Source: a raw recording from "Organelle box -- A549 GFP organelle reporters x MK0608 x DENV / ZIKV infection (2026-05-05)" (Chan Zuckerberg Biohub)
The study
Live A549 human lung adenocarcinoma cells carry one GFP organelle marker and one mCherry virus reporter. Wells combine infection or no infection with MK-0608, an inhibitor of viral genome replication, or its solvent DMSO.

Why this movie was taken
It is one of 16 fields of well F4 (Zika virus plus DMSO), in a collection made to compare organelles and reporters across conditions; it was not chosen for an event. Top left: GFP-TOMM20, mitochondrial outer membrane. Top right: label-free phase, one plane. Bottom left: mCherry pAL17, a ZIKV translocation sensor; from general knowledge, not the record, such sensors are anchored in the endoplasmic reticulum and enter the nucleus if cut by the viral protease. Bottom right: merge, GFP green, mCherry magenta. Spinning-disk confocal, 0.353 µm per pixel. Four frames, at 0, 6, 12 and 18 h after the first; filming began a few hours after virus was added, dose not given. Cells may move, divide or detach unseen between frames. GFP is a maximum projection that may not span the whole cell depth. Fluorescence is shown with gamma 0.7 and fixed contrast, and bright parts can saturate. Bleaching, drift and focus are uncorrected. Comparison wells are uninfected, with DMSO (F2) or 30 µM MK-0608 (F3).

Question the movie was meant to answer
Over 18 h, do the distribution of the sensor, the mitochondria or the cells' appearance change in a Zika-exposed well, and in which cells?

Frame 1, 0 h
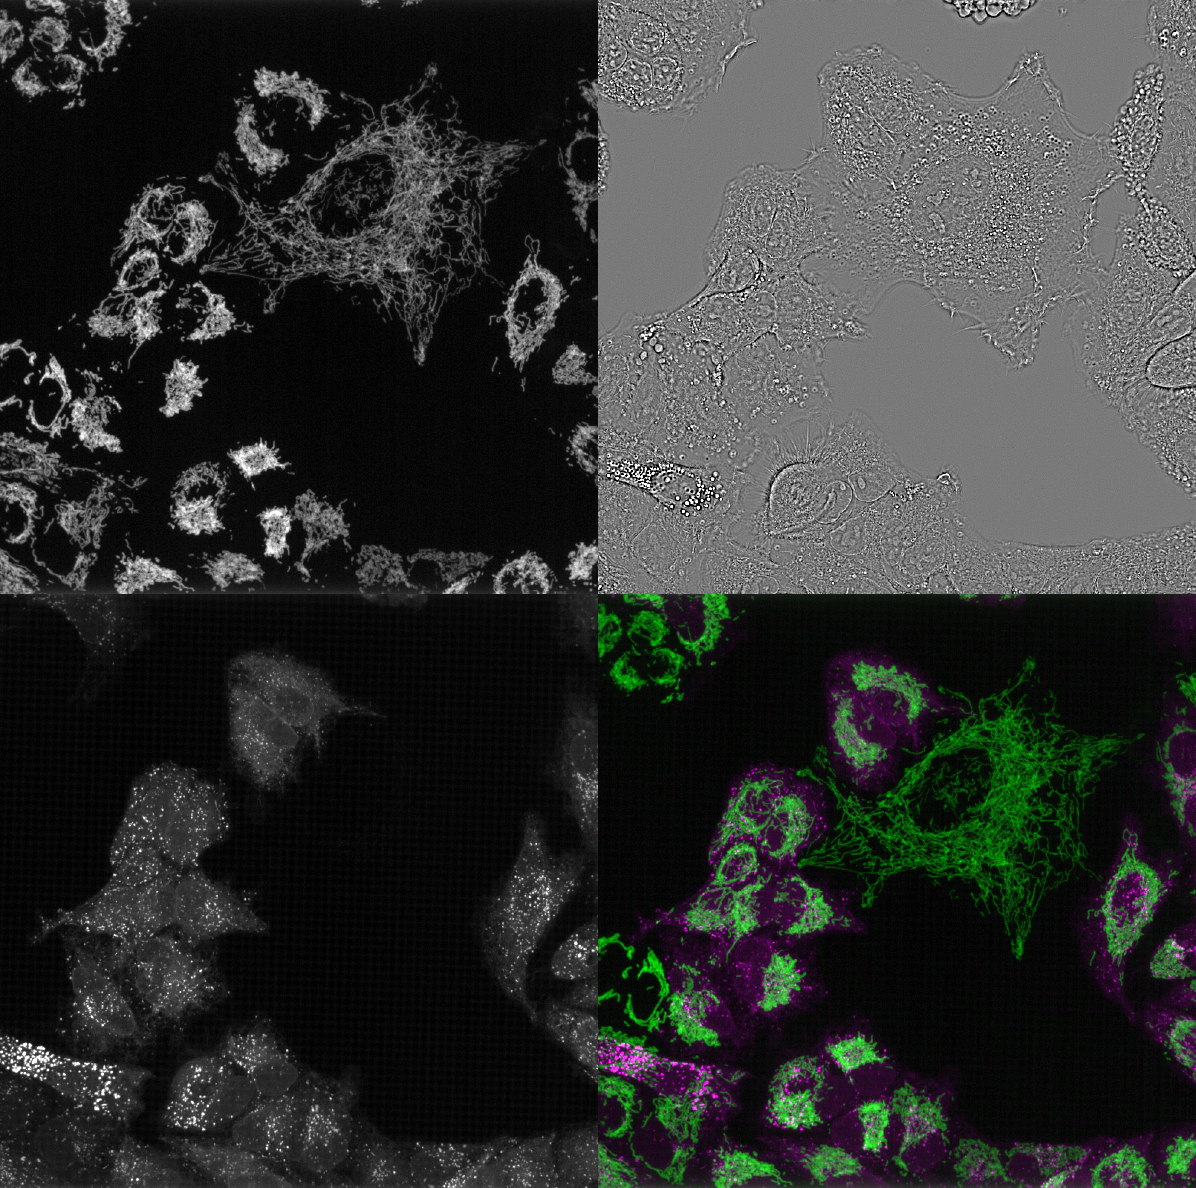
These A549 lung epithelial cells grow as flat, touching islands around open substrate, and the experiment asks whether Zika virus remodels them. In known infections, Zika enters by endocytosis, its RNA is translated at the ER into a polyprotein, and the viral protease NS2B-NS3 helps cut it before replication in ER-derived compartments. The sensor should be cut by the same protease, releasing mCherry to the nucleus; DMSO leaves replication unblocked.

At this early stage, no cell shows clear nuclear enrichment of the sensor. Expressing cells hold a diffuse pool plus many puncta, which may be mCherry collected in lysosomes or sensor aggregates. Expression is uneven: one elongated cell in the lower left island has very bright puncta and is packed with phase-dense granules, while the giant spread cell has almost no sensor and so cannot report protease activity, infected or not.

TOMM20 outlines intact mitochondrial networks. The giant cell spreads long, thin tubules into its extensions, whereas most neighbours pack theirs densely around or beside the nucleus, probably reflecting cell size and spreading. Most cells remain flat and attached. Nothing here identifies an infected cell, and this variety is the baseline for judging later change.

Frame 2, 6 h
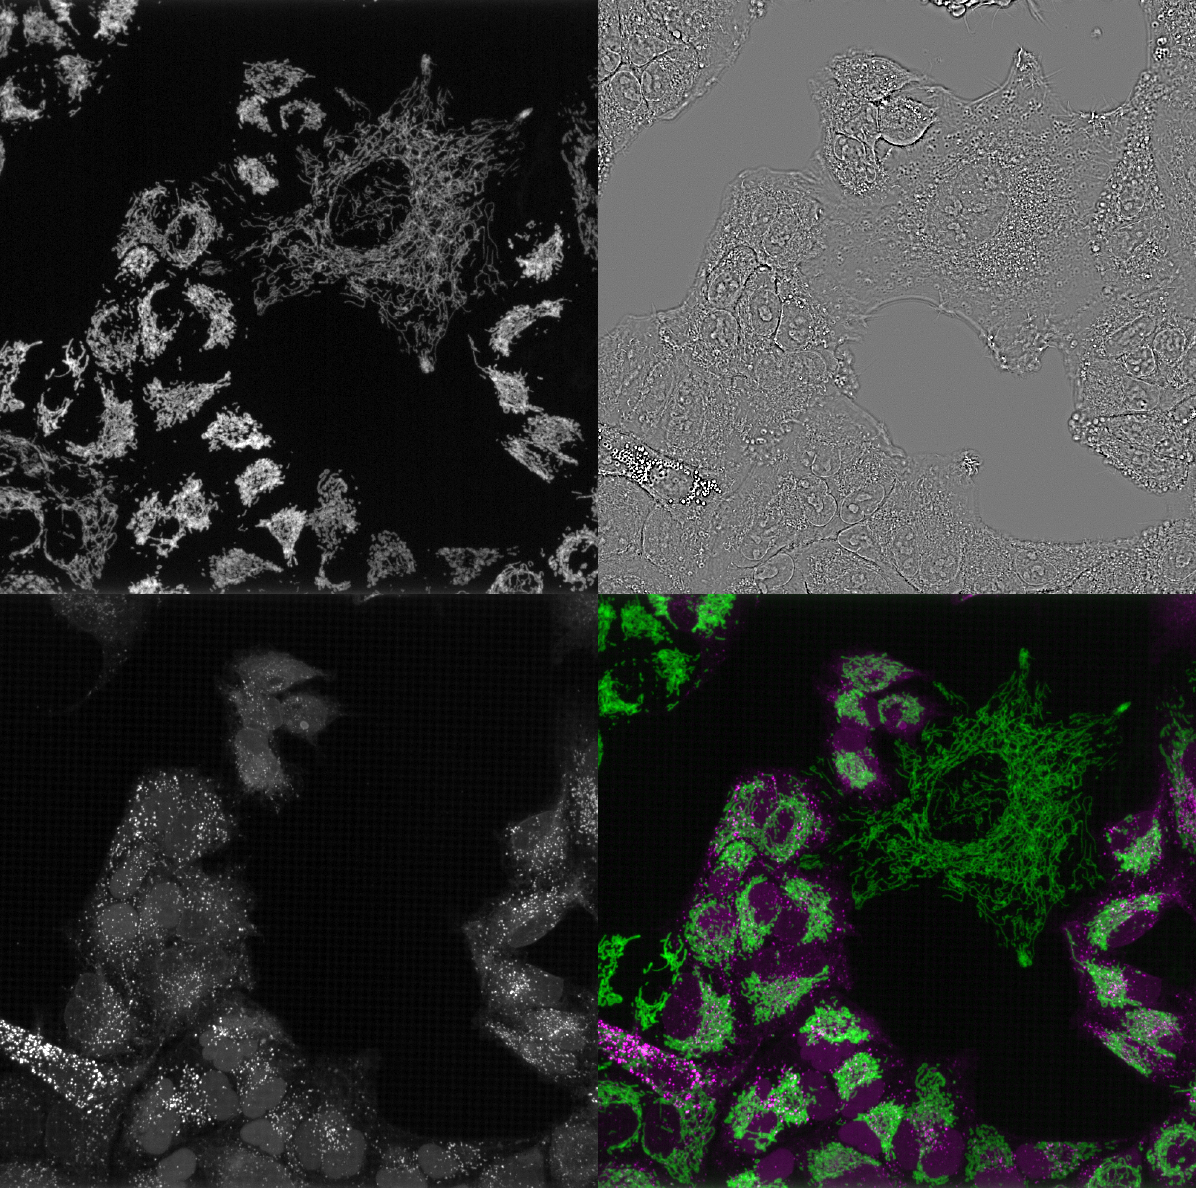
Sensor mCherry has moved into the nuclei of many cells, most clearly across the lower island, where nuclear signal is about 1.8 times its 0 h level, with several in the left island; most of the right-hand group is still diffuse. Smooth ovals brighter than the surrounding cytoplasm now fill the mitochondria-free spaces where nuclei sit. This is what cleavage by NS2B-NS3 should produce, so these cells have probably translated viral polyprotein. Uninfected wells imaged the same way show no comparable shift, which argues against virus-independent release, and a similar sensor in A549 cells entered nuclei from 8 to 9.5 h after Zika was added but not in mock cultures [PMC5850402]. Puncta persist, so part of the sensor pool remains outside nuclei. The very granular cell keeps its bright puncta without a clear nuclear signal, and the giant cell still cannot report.

Mitochondria do not collapse with this shift: reporting cells retain dense networks around or beside nuclei. In the giant cell, tubules have withdrawn from some left-hand extensions although its thin sheet still reaches the left island, and TOMM20 is concentrated at two remaining tips, perhaps because tubules bunch in these narrow ends.

The islands also spread into open substrate, and more cells line the right edge, through migration, division or both. Attachment and spreading continue despite probable protease activity.

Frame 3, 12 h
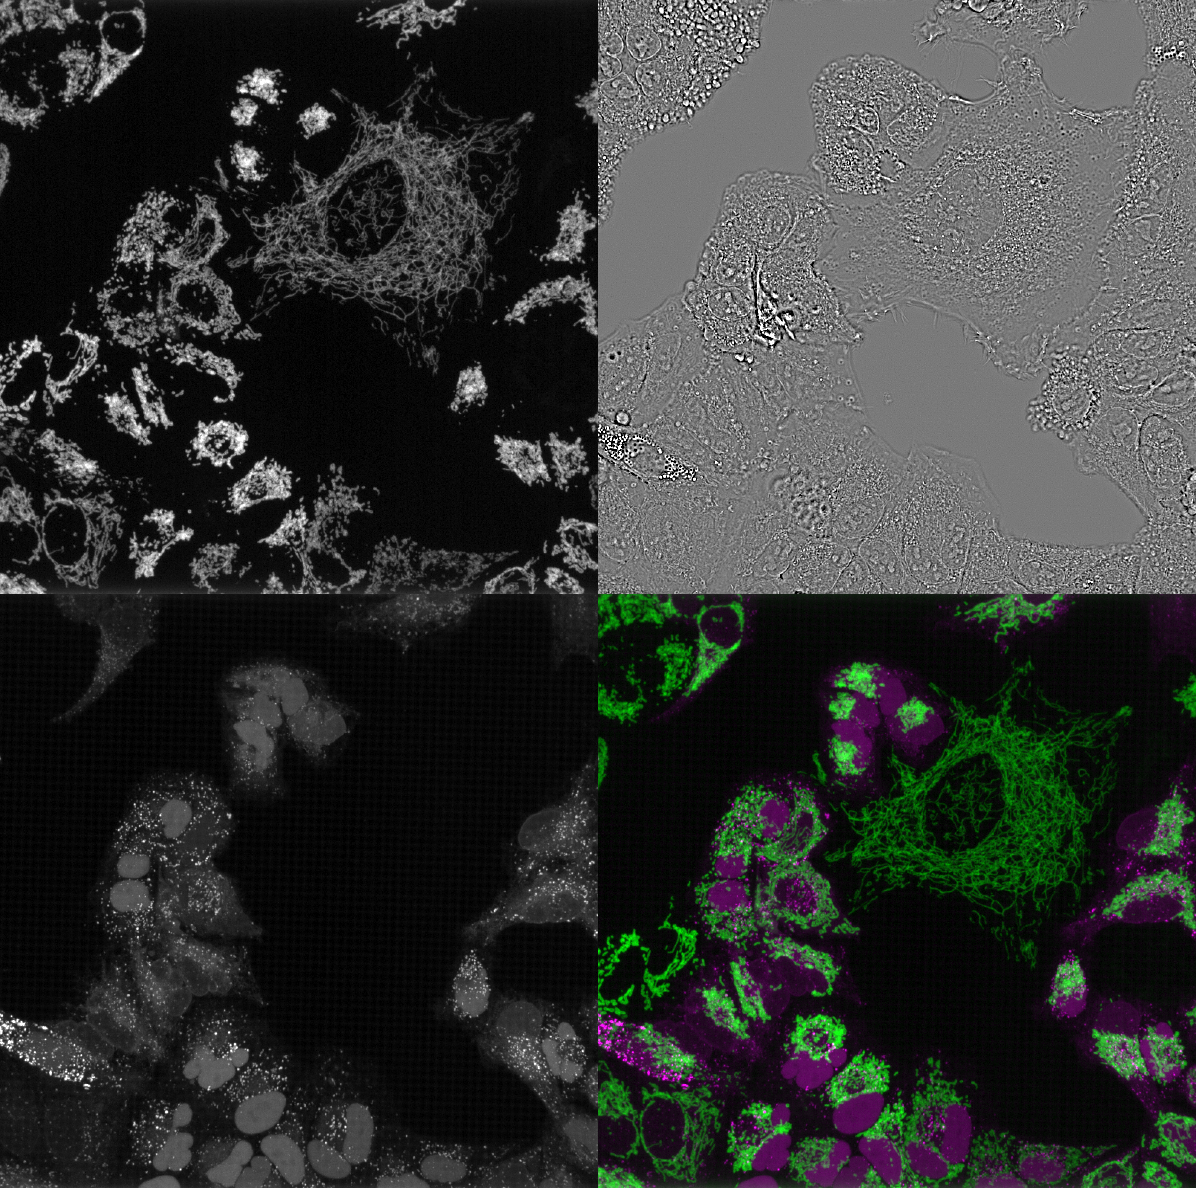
Sensor cleavage has probably continued, because mCherry nuclei now stand well above their cytoplasm in most of the lower island, at nearly three times their 0 h level, and in three upper cells of the left island. At least two right-hand cells have joined them, and the small upper group is turning positive more weakly and unevenly. Cells between the left and lower islands lag, with mCherry still mostly diffuse, which fits asynchronous infection or uneven sensor expression.

Several positive nuclei are indented, and one right-hand nucleus wraps around a hollow full of puncta. In other Zika infections, a replication compartment beside the nucleus dents it into a bean shape [PMC8699624]; that may be happening here, but no ER or viral marker shows it, and shallow lobes are common in uninfected A549 cells of this set.

Mitochondria now change too: the upper left-island cells have lost much of their network to short fragments, and the small group has gathered its mitochondria into compact clumps. Beside the positive left-island cells, where a positive nucleus sat before, a wrinkled phase-dense body with faint, diffuse TOMM20 is probably the first dying cell. A right-hand cell with a bright nucleus is rounded and blebbing, but uninfected cells also bleb, so this alone does not show viral damage. The giant cell keeps long tubules, so fragmentation is not field-wide, but its infection status remains unknown.

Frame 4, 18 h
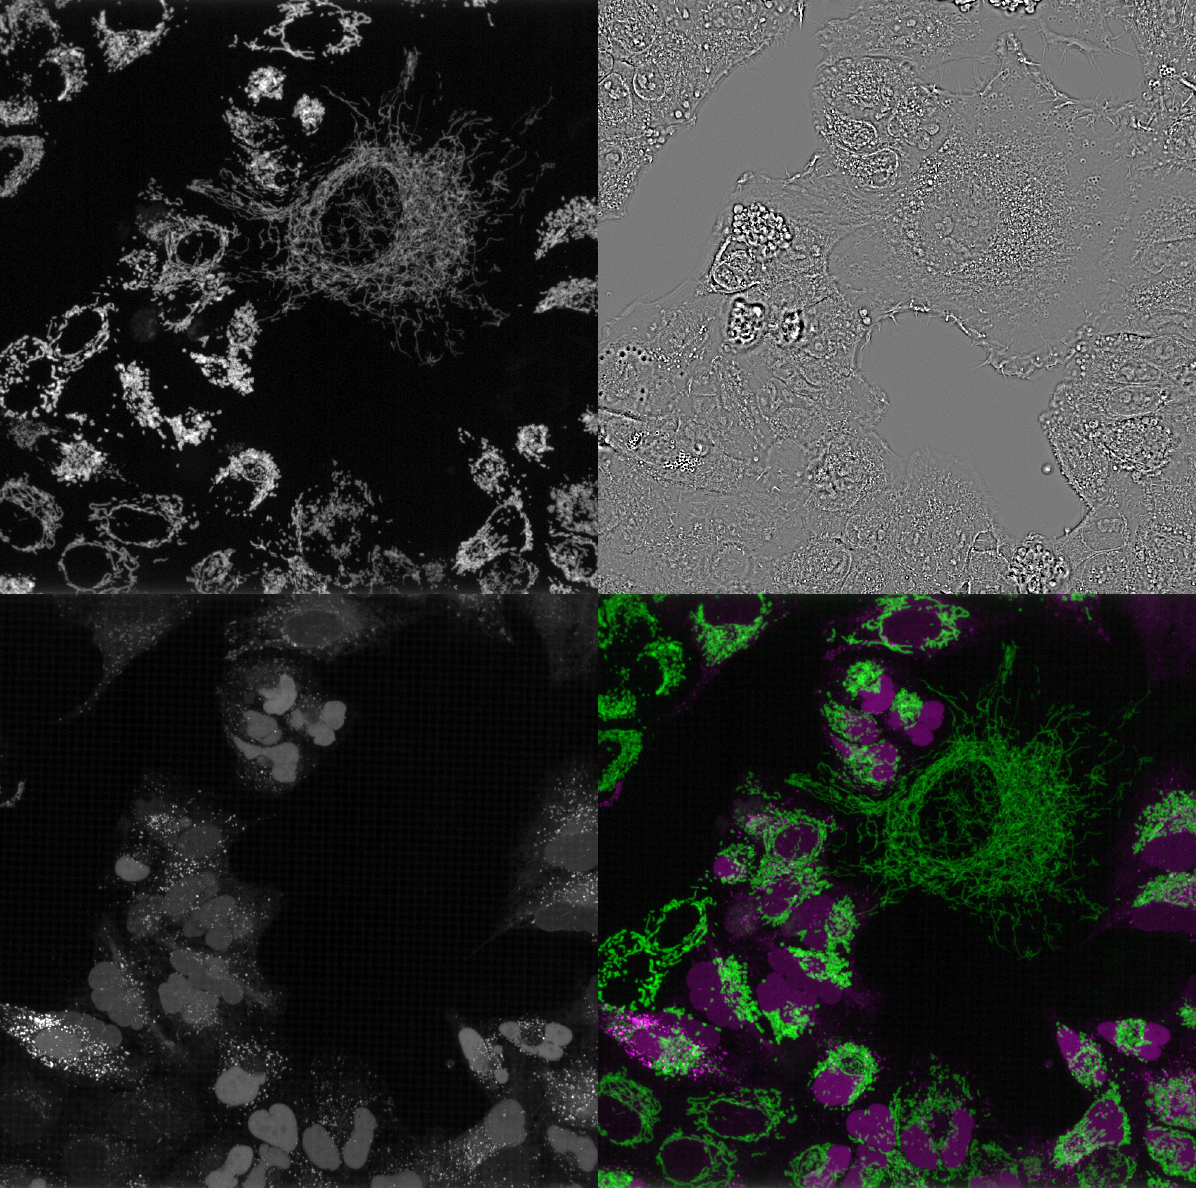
Sensor cleavage has probably spread to the lagging cells: those between the left and lower islands now hold mCherry in clustered or lobed nuclei, and the very granular cell shows a strong nuclear oval among its bright puncta. This favours delayed protease activity over inability to report, though later infection or lower sensor expression could explain the delay. The small upper group has turned strongly positive and its nuclei are more deeply indented into C and lobed shapes, and right-hand nuclei are curved or broken into separate lobes, consistent with growing perinuclear compartments. Mitochondria in crescents or clumps beside nuclei are weaker evidence, since cells here began that way and uninfected cells show the same.

More cells are now probably dying. In the upper left island, phase shows dense, blebbed bodies with only faint, diffuse TOMM20 at or near the places where nuclei were positive, and only one of the three bright nuclei remains. Another blebbed cell lies among the lower right cells. Late infection could cause this: with a similar sensor in A549 cells, over half died within 16 h of nuclear entry [PMC5850402]. Which cells died was not followed here.

The giant cell keeps long tubules, denser on the same side of its nucleus as at the start, and sensor-poor cells at lower left keep tubular rings. Without a readable sensor, they cannot serve as uninfected controls. Replication dependence remains untested, because it needs infected cells given MK-0608.

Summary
Zika virus translates its polyprotein at the ER, where its NS2B-NS3 protease should also cut the sensor and send mCherry into the nucleus. At 0 h, expressing cells held diffuse and punctate sensor with no clear nuclear enrichment, around dense, intact mitochondrial networks. By 6 h, many lower-island nuclei and several in the left island were brighter than their cytoplasm, while mitochondria stayed networked and the islands spread. By 12 h, nuclear contrast was strong in the lower island, three left-island cells and at least two right-hand cells, and building in the small upper group; mitochondria had fragmented in the upper left island and clumped in the small group, and one left-island cell had probably begun to die. By 18 h, lagging cells and the small group had turned positive, some nuclei were deeply hollowed, and left-island and lower-right cells were blebbed and probably dying. This order fits asynchronous infection, with protease activity preceding visible damage. The giant sensor-poor cell kept long tubules throughout, denser on one side of its nucleus from the start.

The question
Largely yes for the sensor. It is not nuclear at 0 h, is nuclear in many expressing cells at 6 h, and in more of them and more strongly at 12 and 18 h; lower-island nuclear signal rises nearly threefold by 12 h. Two uninfected DMSO fields and one uninfected MK-0608 field show no comparable change over the same 18 h, and another Zika field of this well does, so the shift is probably viral. Mitochondria change less uniformly: fragments in the upper left island and compact clumps in the small group at 12 h. Crescents and clumps beside nuclei are not specific, because uninfected cells show them too. Appearance changes locally, through coarsening and a first collapsed cell at 12 h and more probable deaths at 18 h; surface blebs alone also occur without virus. Sensor-poor cells, including the giant cell, keep tubules, but their infection status is unknown. Replication dependence is untested, since the MK-0608 well compared here is uninfected.

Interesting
1. Some positive nuclei become C-shaped or wrap around a hollow at 12–18 h, and in the small upper group mitochondrial clumps sit in or against the hollows. Zika compartments are known to dent nuclei into bean shapes [PMC8699624]. Shallow lobes are common in uninfected A549 cells here, but hollows this deep were not seen in the three uninfected fields checked. Confidence is moderate; multinucleation could mimic it. Test with DNA, lamin and double-stranded RNA staining.

2. In the left island, dense bodies appear where positive nuclei had been, within about 6–12 h of nuclear entry. Infected cells may therefore die soon after protease activity becomes visible, as in other A549 work, where over half died within 16 h [PMC5850402]. Confidence is moderate, since cells were not followed between frames. Test by tracking at 10-minute intervals with a caspase reporter. Fading bright puncta are not a comparable sign, because they also fade in uninfected wells.

3. The small upper group has two mitochondrial crescents at 0 h and four masses at 6 h, then becomes moderately positive by 12 h and strongly by 18 h. Its cells may have divided before or during early infection, and daughters could inherit virus and turn positive together. Confidence is low, since no division was seen and movement could explain it. Test by lineage tracking with a nuclear marker.

